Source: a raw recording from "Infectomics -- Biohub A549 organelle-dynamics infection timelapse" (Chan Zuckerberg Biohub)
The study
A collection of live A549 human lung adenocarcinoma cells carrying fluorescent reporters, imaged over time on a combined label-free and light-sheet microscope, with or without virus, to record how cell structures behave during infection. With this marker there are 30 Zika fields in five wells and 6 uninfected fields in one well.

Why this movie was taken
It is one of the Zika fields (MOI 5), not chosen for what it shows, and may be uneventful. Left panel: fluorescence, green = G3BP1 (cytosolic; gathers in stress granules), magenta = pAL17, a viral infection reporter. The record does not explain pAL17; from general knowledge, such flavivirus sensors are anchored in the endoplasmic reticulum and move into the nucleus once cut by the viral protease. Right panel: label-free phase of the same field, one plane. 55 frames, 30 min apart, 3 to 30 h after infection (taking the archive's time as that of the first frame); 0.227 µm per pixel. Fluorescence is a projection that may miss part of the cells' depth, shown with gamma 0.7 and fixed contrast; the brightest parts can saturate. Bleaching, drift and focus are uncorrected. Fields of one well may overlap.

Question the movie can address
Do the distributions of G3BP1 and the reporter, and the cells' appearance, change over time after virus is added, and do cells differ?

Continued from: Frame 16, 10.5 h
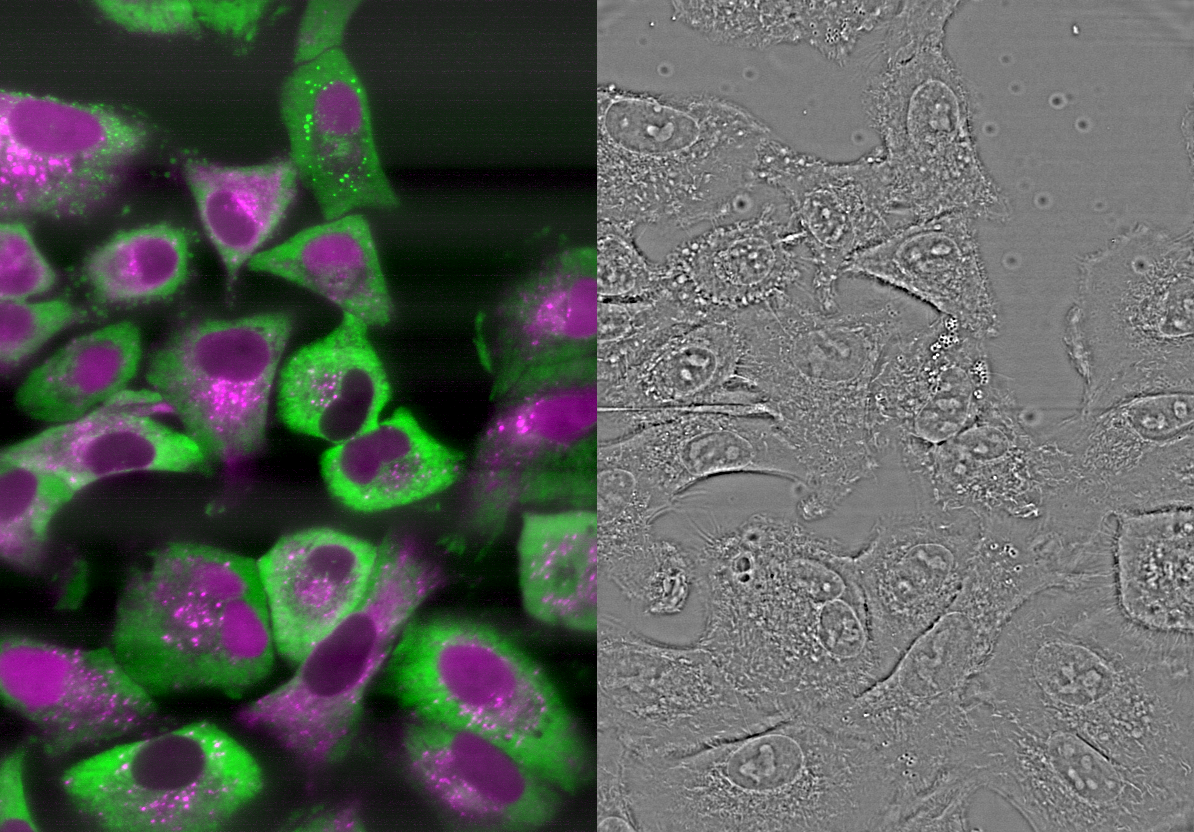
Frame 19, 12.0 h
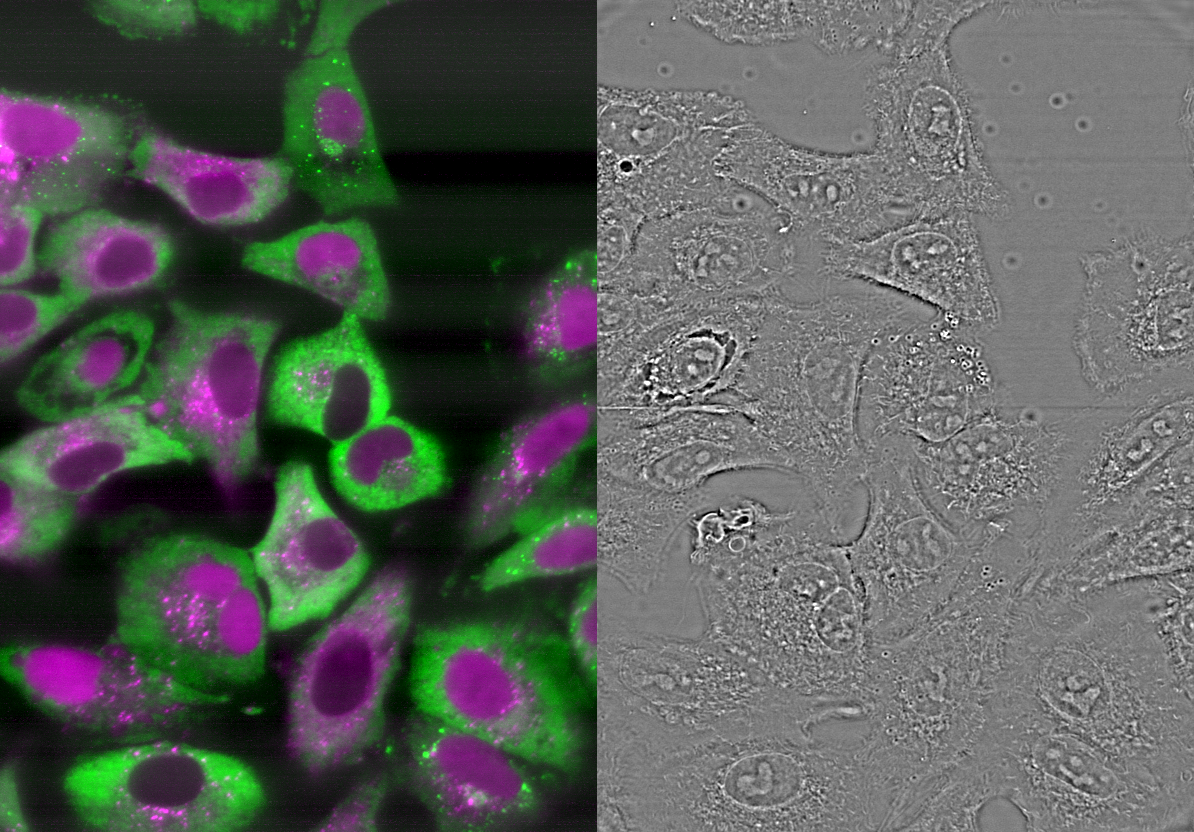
The G3BP1 granule response is spreading. In the tall cell a juxtanuclear G3BP1 cluster grows to a peak near 11.5 h and then fades, while the scattered foci persist in similar number, so the cluster turns over but the response does not end. This may be transport along microtubules followed by partial disassembly. Foci are now obvious in the large upper-left cell and appear in cells along the right edge and in the lower-right cell. Nuclear pAL17 goes on rising in the tall, upper-left and large lower-right cells, consistent with protease-driven import, yet the large lower-right cell still keeps G3BP1 mostly diffuse, as does the binucleate cell. Reporter import therefore runs ahead of condensation in several cells. The G3BP1-bright pair stays diffuse; its lower member's nucleus has begun to brighten, while the upper one's stays dark.

The right-edge mitotic cell divided by 11.0 h; one respread daughter now carries foci, so division did not protect it. In an oval left-hand cell, a refractile, G3BP1-excluding zone opens around the nucleus, probably vacuoles; swollen ER, known in Zika infection (PMC6971992), or macropinosomes are possible.

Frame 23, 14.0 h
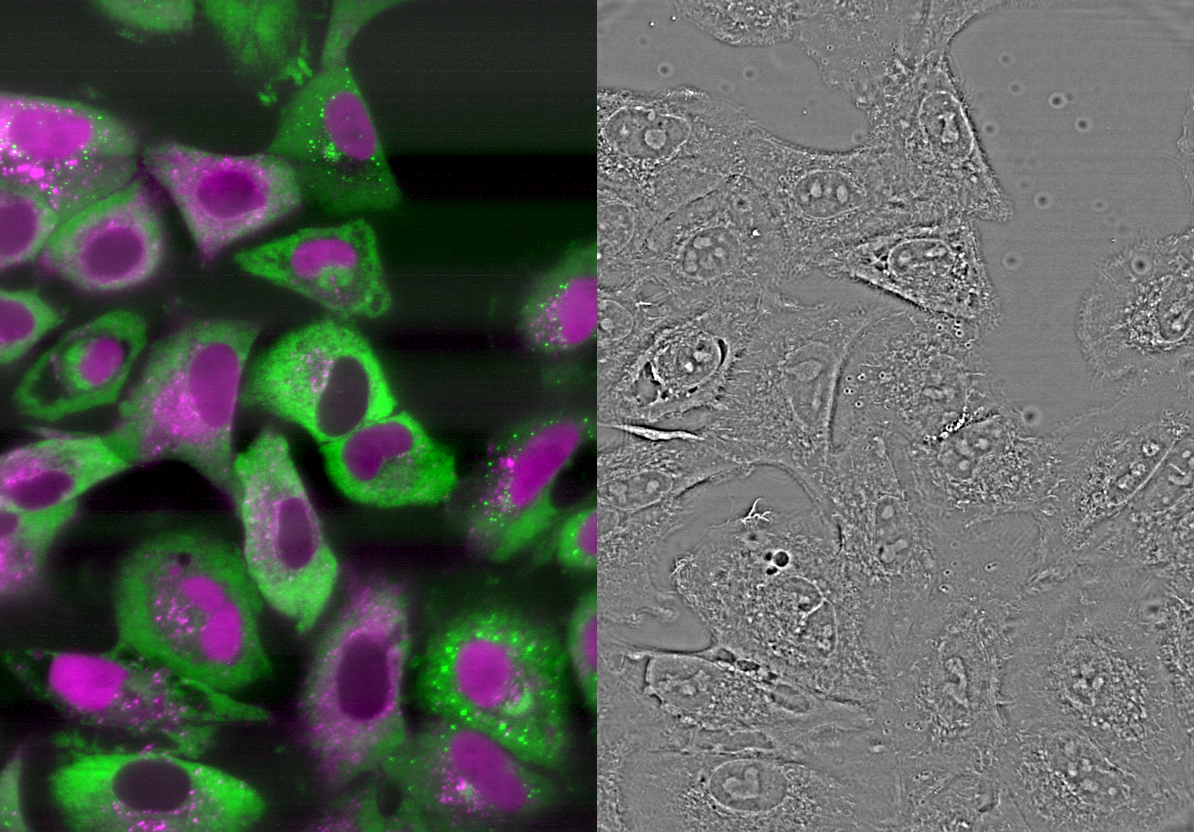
G3BP1 granules now form and dissolve out of step between neighbouring cells. In the large cell at lower right, G3BP1 stays largely diffuse until 13.5 h, then condenses into many foci around the nucleus by 14.0 h, about five hours after its nuclear pAL17 began to climb. The cell just below it, which carried foci at 12.0 h, has lost most of them. The tall cell instead keeps its scattered foci throughout, with a juxtanuclear cluster visible again. Repeated assembly and dissolution is known in other infections, such as hepatitis C, where PKR and eIF2α dephosphorylation compete; here that remains a guess.

Vacuolation also spreads. The triangular upper cell acquires G3BP1-excluding spaces and a refractile texture within the last half hour, the lower-left cell develops similar gaps from 13.5 h, and the oval cell's clear zone persists. Zika-induced ER swelling is plausible, but macropinosomes remain possible.

Nuclear pAL17 has reached more than twice its starting level in the upper-left and binucleate cells, too large and lasting to blame on depth alone. The binucleate cell still lacks clear granules, so the two readouts need not coincide.

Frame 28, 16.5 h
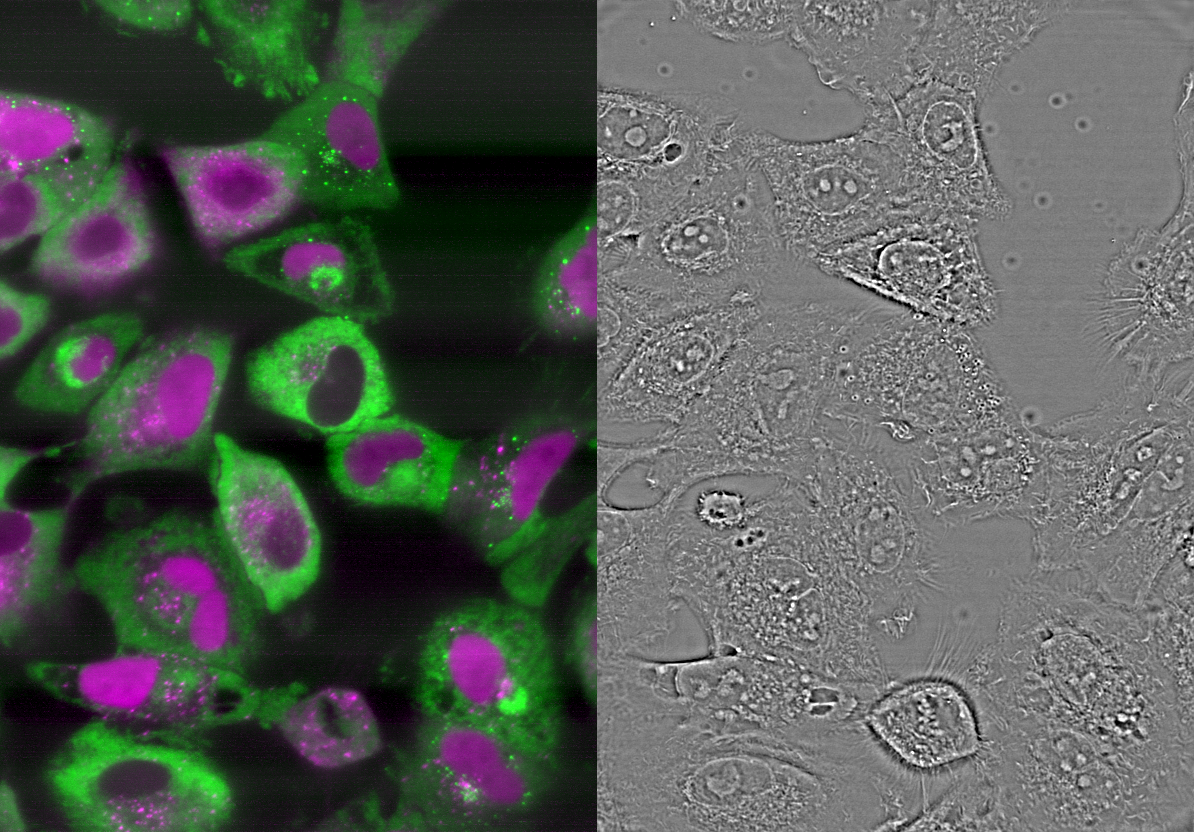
Stress granules are now consolidating beside nuclei. In the large lower-right cell, the scattered G3BP1 foci of 14.0 h give way by 15.0 h to a bright juxtanuclear mass that persists, probably through microtubule-based gathering and fusion plus loss of peripheral foci. The triangular and oval cells also concentrate G3BP1 in nuclear indentations. Flavivirus replication membranes can collect there and Zika can recruit G3BP1 to them, so these patches may not be ordinary stress granules; neither marker settles this. The lower cell of the G3BP1-bright pair forms foci around 15.0 h and loses them within an hour or so, another brief response.

The oval cell's perinuclear gaps close by about 15.0 h, so its vacuolation was reversible, favouring macropinosomes over progressive ER swelling.

Nuclear pAL17 rises in the cell just right of the oval one, consistent with delayed protease-driven import. The bottom-centre cell, whose nuclear pAL17 stayed low, rounds up with retraction fibres and loses its distinct nuclear compartment, probably entering mitosis; infection progress likely differs between cells.

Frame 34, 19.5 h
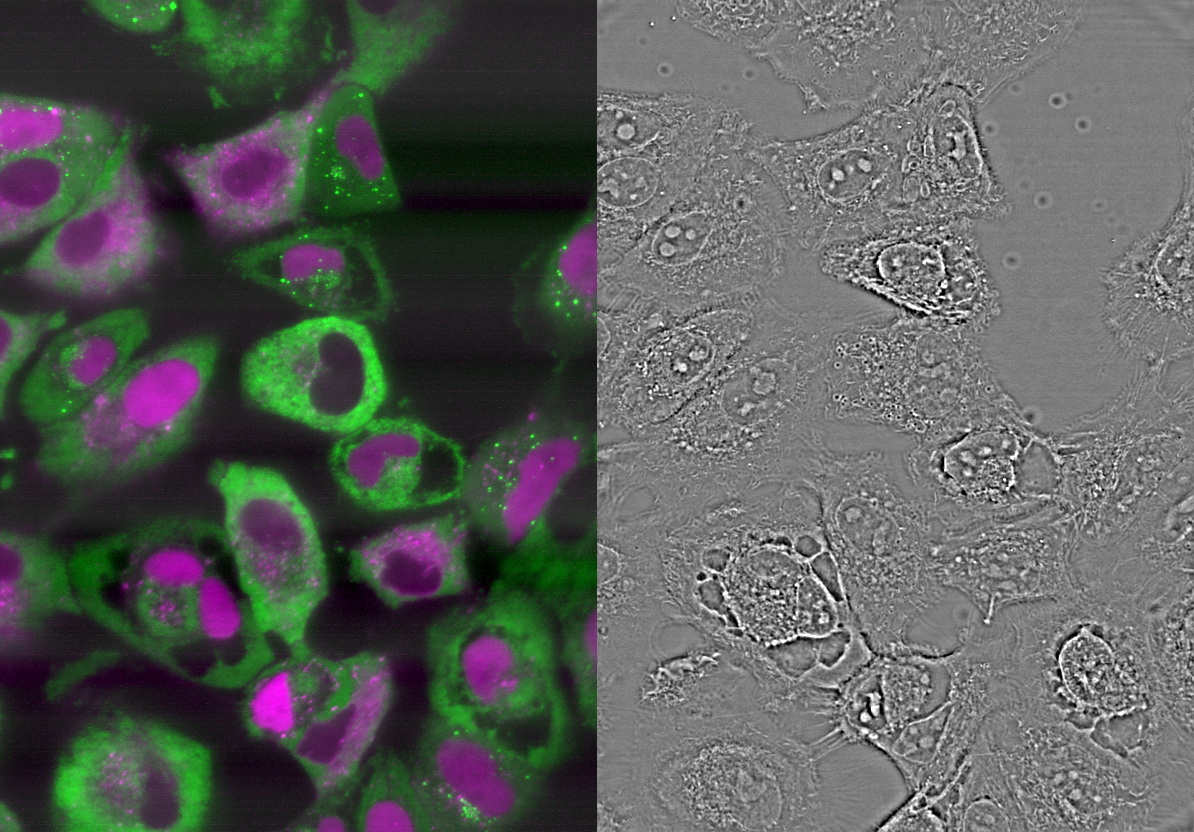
Perinuclear vacuolation becomes the main response. In the binucleate cell, small G3BP1-excluding gaps encircle the nuclear region from about 17.5 h, then enlarge into broad spaces bridged by cytoplasmic strands; the large lower-right cell and the lower cell of the G3BP1-bright pair also open large vacuoles. This progression fits ER-derived swelling, known in Zika infection, better than the oval cell's reversible gaps did, though neither marker identifies the membrane. All three cells have more nuclear pAL17 than the pair's upper cell, which remains unvacuolated, suggesting a link with infection.

Juxtanuclear G3BP1 masses disperse at different times: by 17.5 h in the oval cell, but only near 19.5 h at lower right. The tall cell keeps foci.

The bottom-centre cell divides by 17.0 h. One daughter migrates upward and respreads; both have low nuclear pAL17. Beside the other, the cell with the brightest pAL17 nucleus retracts as that nucleus shrinks and brightens, probably by compaction; early death is possible but unproven.

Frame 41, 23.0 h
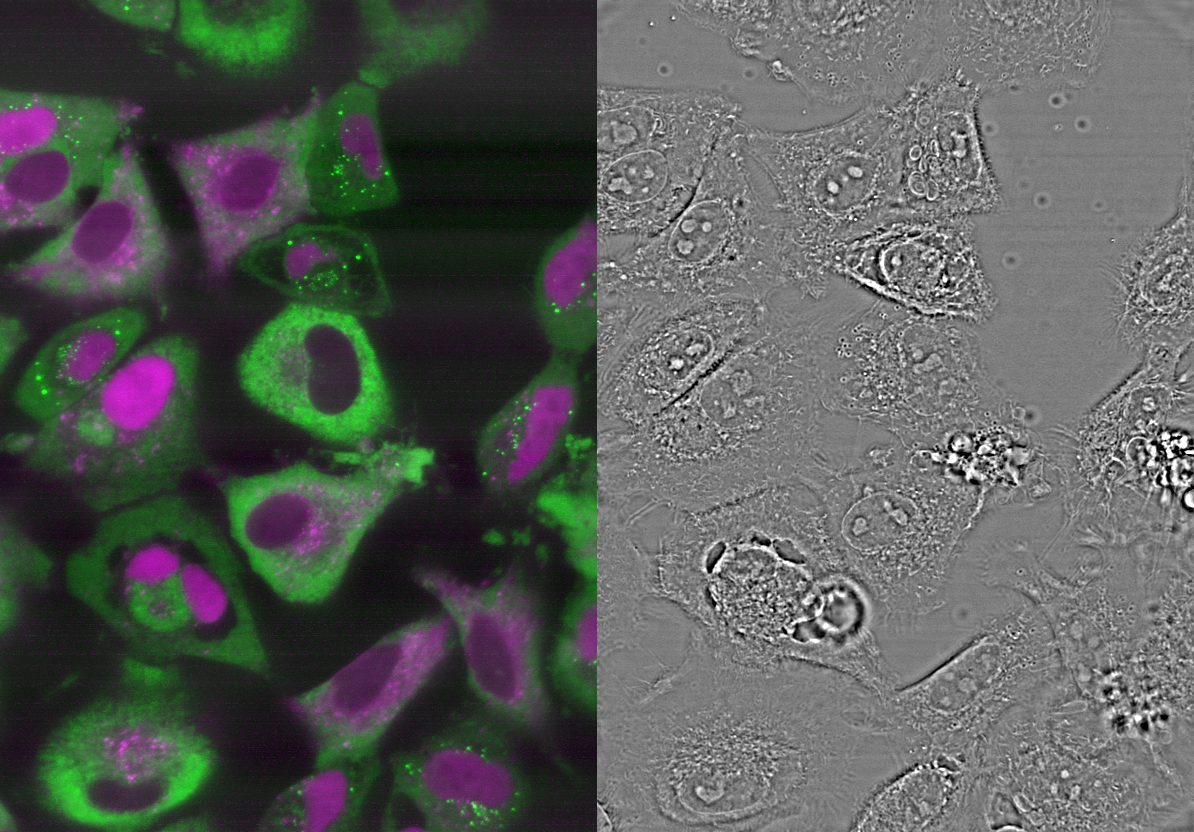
Cell death now overtakes parts of the field, apparently quickly and selectively. Between 19.5 and 20.0 h, the cell with the compact, very bright pAL17 nucleus and the large vacuolated lower-right cell both collapse into refractile, blebbed remnants without a clear pAL17 nucleus, so that compaction probably was early death. The blebbing suggests apoptosis, but the vacuolation beforehand would also fit the paraptosis-like death reported in Zika infection (PMC6971992), and no marker separates them.

The lower cell of the G3BP1-bright pair takes another route: its large vacuole closes by 21.0 h as G3BP1 foci form, then it collapses between 22.0 and 22.5 h. A flat right-edge cell forms foci at 20.5 and 21.0 h and is diffuse again by 21.5 h; blebbed remnants appear there at 22.5 h. The granules were therefore already gone when that area broke down, although which cell left the remnants is not certain. The binucleate cell survives with smaller vacuoles, so vacuolation is partly reversible and does not commit a cell to immediate death.

The low-pAL17 daughters spread and elongate near the vacated space. Bright pAL17 nuclei persist in some living cells, so infection, if reported, does not set one death time.

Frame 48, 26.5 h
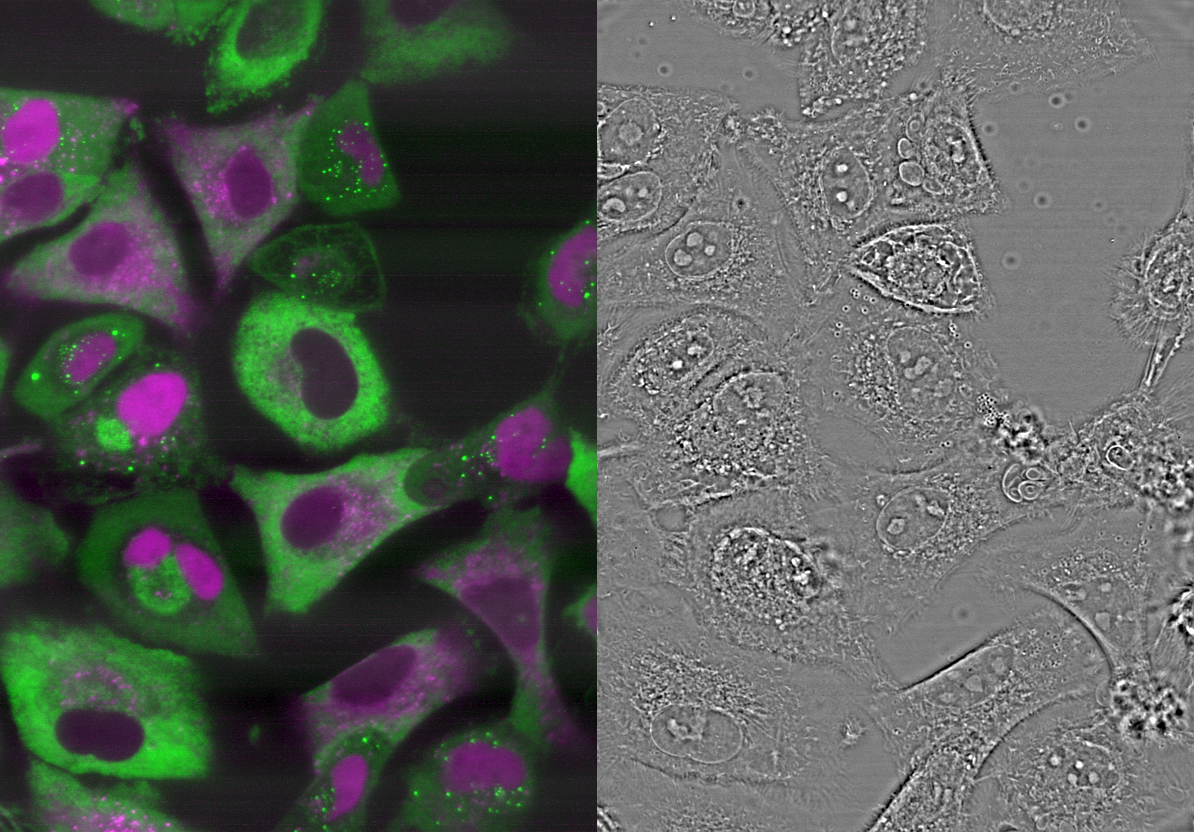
Stress responses now diverge among living cells, with no new blebbing collapse clearly visible. In the cell with the very bright pAL17 nucleus beside the oval cell, a diffuse juxtanuclear G3BP1 patch sharpens between 24.0 and 26.0 h while small foci appear and the peripheral cytosol dims. This fits condensation or recruitment of G3BP1 to clustered replication membranes, which in A549 cells gather on one side of the nucleus at the microtubule-organizing centre (PMC13288479), though neither marker tells these apart.

The binucleate cell's perinuclear vacuoles shrink until little gap remains by 26.5 h, yet both nuclei keep strong pAL17. Vacuolation can therefore reverse without loss of that signal, weakening the earlier case for progressive ER swelling.

The refractile triangular cell loses much of its nuclear pAL17 from 23.5 h but keeps its outline and its G3BP1 foci. Leakage from the nucleus is possible, as is nuclear displacement out of depth; the stress response itself has not resolved.

At the top edge, a G3BP1-bright cell rounds up at 24.5 h with radiating retraction fibres and is spread again by 25.0 h, still tethered by a thin strand to a neighbour, so it probably divided. The upper cell of the former G3BP1-bright pair and the spreading lower-left cell keep low nuclear pAL17 and diffuse G3BP1, consistent with absent or delayed infection.

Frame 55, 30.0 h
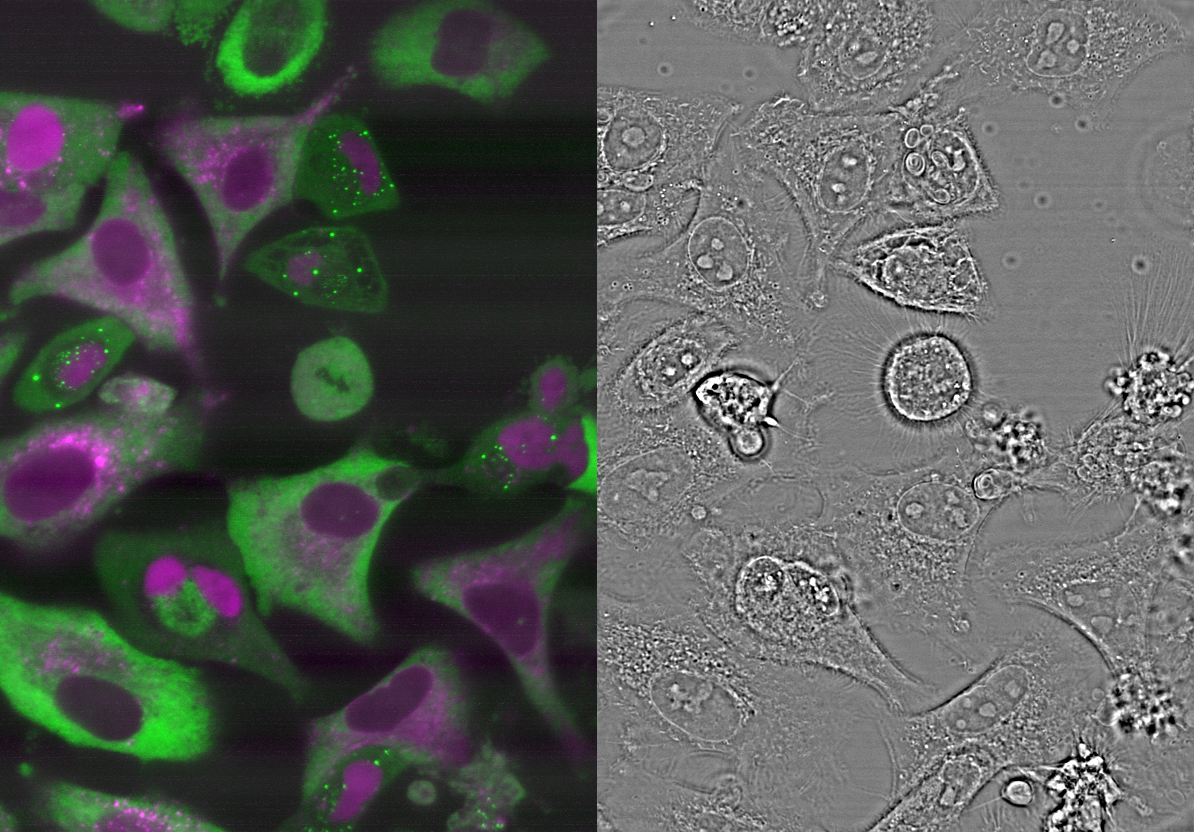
Fates now separate sharply. Several cells with raised nuclear pAL17 die one by one, while low-pAL17 cells still divide. The cell beside the oval one holds its bright nucleus and juxtanuclear G3BP1 patch until 27.5 h, then collapses within half an hour into blebs and one compact pAL17 sphere, probably a condensed nucleus, which is gone from view by 30.0 h. The foci-bearing lower-right cell breaks up between 28.5 and 29.0 h, and a right-edge cell between 29.5 and 30.0 h. This resembles apoptosis, again untested. Sharpened G3BP1 preceded the first death, but the binucleate cell survives with a similar patch and bright nuclei.

A cell at the upper right edge is rounded with retraction fibres at 27.0 h and spreads from 27.5 h with low nuclear pAL17 and diffuse G3BP1, probably after mitosis. The upper cell of the former G3BP1-bright pair rounds up only at 30.0 h, with a G3BP1-excluding bar, probably its metaphase plate. Both are consistent with absent or delayed infection. A neighbour with dense pAL17 puncta but a fairly dim nucleus crawls in from the left beside the debris.

The triangular cell keeps its foci and partly regains nuclear pAL17, so its earlier loss was more likely displacement out of depth than leakage in slow death.

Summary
Zika RNA translated at the ER can activate PKR, which stalls translation so that G3BP1 condenses with mRNA; pAL17, if it is a protease-cut sensor, should then accumulate in nuclei. In this field, A549 cells first behave as a healthy dividing population that respreads within about an hour of mitosis. The reporter moves first: nuclear pAL17 starts to rise near 7 to 8 h in the binucleate, oval and tall cells, and roughly doubles or more in several cells. G3BP1 stays diffuse until 10.5 h, when the tall and upper-left cells abruptly form foci; others follow by 12 to 14 h. Foci persist in some cells and dissolve in others, and patches gather beside nuclei. Perinuclear vacuoles widen by 19.5 h, then close in the binucleate cell by 26.5 h. Blebbing, apoptosis-like collapses begin near 20 h and recur until 30 h, mostly in cells with raised nuclear pAL17 or foci. Meanwhile, low-pAL17 cells with diffuse G3BP1 spread and divide, and one is probably in metaphase at 30 h.

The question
The movie answers it largely yes. Both distributions and cell appearance change, and cells differ strongly. Of 17 nuclei that could be followed for at least seven hours, 7 brightened more than 1.6-fold, against 1 of 44 in two uninfected fields, where sampled frames show no comparable foci or vacuolation and cells grow crowded. Two other Zika wells also develop bright nuclei, foci and blebbed remnants. The rise is therefore associated with virus and precedes granules in several cells, but the readouts do not match exactly: the binucleate cell has bright nuclei with no early foci. What remains open is cause, since viral RNA and protein are not marked, only one control well exists, and depth or nuclear compaction can alter pAL17 brightness.

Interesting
1. The tall cell carries foci without a break from 10.5 to 30.0 h and outlives many neighbours, while the pair's lower cell forms and loses them within about an hour. Lasting foci may be RNase L-dependent bodies, the small G3BP1 granules that A549 cells make in response to double-stranded RNA (PMC7008361), and brief ones stress granules. Confidence is high for persistence, low for identity. Compare RNase L- and PKR-knockout cells, and add cycloheximide, which should dissolve true stress granules.

2. The binucleate cell loses its large vacuoles yet keeps bright pAL17 nuclei and a G3BP1-rich patch between them at 30.0 h. Vacuolation may be a recoverable ER or endocytic response. The patch might be G3BP1 on replication membranes: G3BP1 colocalizes with Zika double-stranded RNA (PMC6613768), and in A549 cells the replication vesicles cluster on one side of the nucleus, which delays death pathways (PMC13288479). That could help explain its survival. Reversal is clear, identities are not. Test with an ER marker, dextran uptake, and dsRNA, NS3 and vimentin staining.

3. Foci-bearing cells, and the binucleate cell, have dimmer diffuse G3BP1 than low-pAL17 neighbours at 30.0 h. Condensation, reduced synthesis or thinner cytosol could contribute. Confidence is moderate. Measure whole-volume G3BP1 and puromycin incorporation per cell.

